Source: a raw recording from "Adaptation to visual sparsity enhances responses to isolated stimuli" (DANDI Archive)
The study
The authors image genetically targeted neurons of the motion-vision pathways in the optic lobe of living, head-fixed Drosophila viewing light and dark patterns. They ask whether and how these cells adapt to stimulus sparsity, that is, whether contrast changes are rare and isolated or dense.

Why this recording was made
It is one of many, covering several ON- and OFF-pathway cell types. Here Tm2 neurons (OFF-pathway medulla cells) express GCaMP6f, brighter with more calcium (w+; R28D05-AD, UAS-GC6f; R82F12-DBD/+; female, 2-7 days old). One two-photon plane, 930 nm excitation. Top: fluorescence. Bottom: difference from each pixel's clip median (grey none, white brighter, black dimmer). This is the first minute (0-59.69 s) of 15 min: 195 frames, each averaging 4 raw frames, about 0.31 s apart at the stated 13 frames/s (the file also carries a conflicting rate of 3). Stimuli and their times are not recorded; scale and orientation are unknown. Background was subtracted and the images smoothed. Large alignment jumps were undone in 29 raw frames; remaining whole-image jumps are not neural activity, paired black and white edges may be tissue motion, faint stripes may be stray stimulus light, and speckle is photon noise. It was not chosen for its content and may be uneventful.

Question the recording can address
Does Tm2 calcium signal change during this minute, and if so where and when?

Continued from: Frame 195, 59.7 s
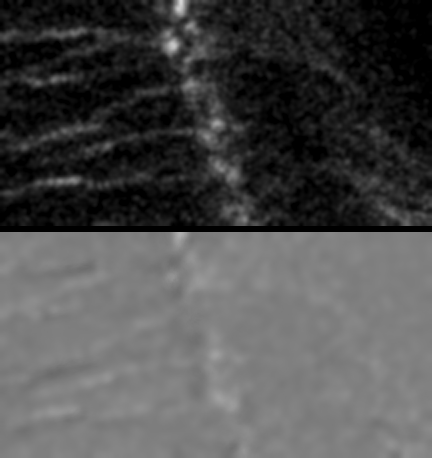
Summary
Tm2 neurons carry OFF signals from medulla to lobula. From other work, dimming depolarizes them through L2 and calcium enters through voltage-gated channels, which GCaMP6f reports. In this movie, columns in a probable medulla band and its incoming neurites rose repeatedly and on a regular schedule. An early, slower rise (0.3-2.5 s) waned over about two seconds. Nine strong rises followed, near 7.7, 13.2, 20.0, 25.5, 32.3, 37.8, 44.3, 49.6 and 56.6 s, with gaps of about 5.5 to 7 s. Every second one repeats after about 12.3 s. Those at 13.2, 25.5, 37.8 and 49.6 s swept from the far to the near end of the band; the others ran from near to far, clearly at 20.0 and 56.6 s and more weakly at 7.7, 32.3 and 44.3 s. Most excess calcium cleared within about a second, in arbors and neurites alike, probably as entry stopped and pumps and exchangers took over. Between these events, single columns or small groups brightened, as at 13.8, 34.8 and 48.0 s, which fits separate local inputs. Tissue displacement, strongest from 14.8 to 16.6 s, explains many weaker changes. The strip beyond the band is probably Tm2 axons in the second optic chiasm (PMC6797552); it gained modestly in some events. An edge moving back and forth is the likely drive, but the stimulus is not recorded.

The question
Yes, Tm2 calcium changes, and the movie answers this clearly for the nine strong events, partly overall. Arbors and neurites brighten in place without matching dark edges, and in several events one half of the band falls as the other rises, which neither motion nor focus can do. In another Tm2 fly from this set, rises occur within about 0.6 s of the same nine times and with the same alternating order, so the schedule is very probably set by the stimulus. Smaller rises are less certain: 15.7 s shows large displacement, and 59.7 s is mostly paired edges. Decreases below median do not establish inhibition. Lobula terminals are not clearly in view. Peak heights vary without a steady decline, but adaptation cannot be judged without stimulus times.

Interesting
1. Strong activity crosses the band in alternating directions about every 6 s: the far end leads at 12.9, 25.2, 37.5 and 49.5 s, the near end at 19.7, 32.0 and 56.3 s. Shared timing in another fly makes a moving pattern likely; its shape is a guess. Mi1 cells, an ON type, rise at nearly the same times in a third fly, so the pattern probably holds both light and dark edges. Aligning to stimulus times and mapping receptive fields would test it.

2. Neurites and arbors do not peak or fade in a fixed order. One far-end neurite outlasts its arbors after 20.0, 25.5 and 49.6 s, but across all events the two decay alike, so a general clearance difference is not supported. Staggered input or focus could explain the exceptions. A calcium-insensitive red marker and brief, isolated flashes would separate these.

3. One oblique axon rises by about a third to a half near 7.7, 20.0, 25.5, 37.5 and 49.5 s, much less than the arbors, and not clearly at 13.2, 44.3 or 56.6 s. Axons may take in less calcium than synaptic arbors, or this one may slip out of plane. Confidence is moderate because motion changes its visibility. Volumetric imaging of single labelled Tm2 cells, following each axon to its terminal, would test it.

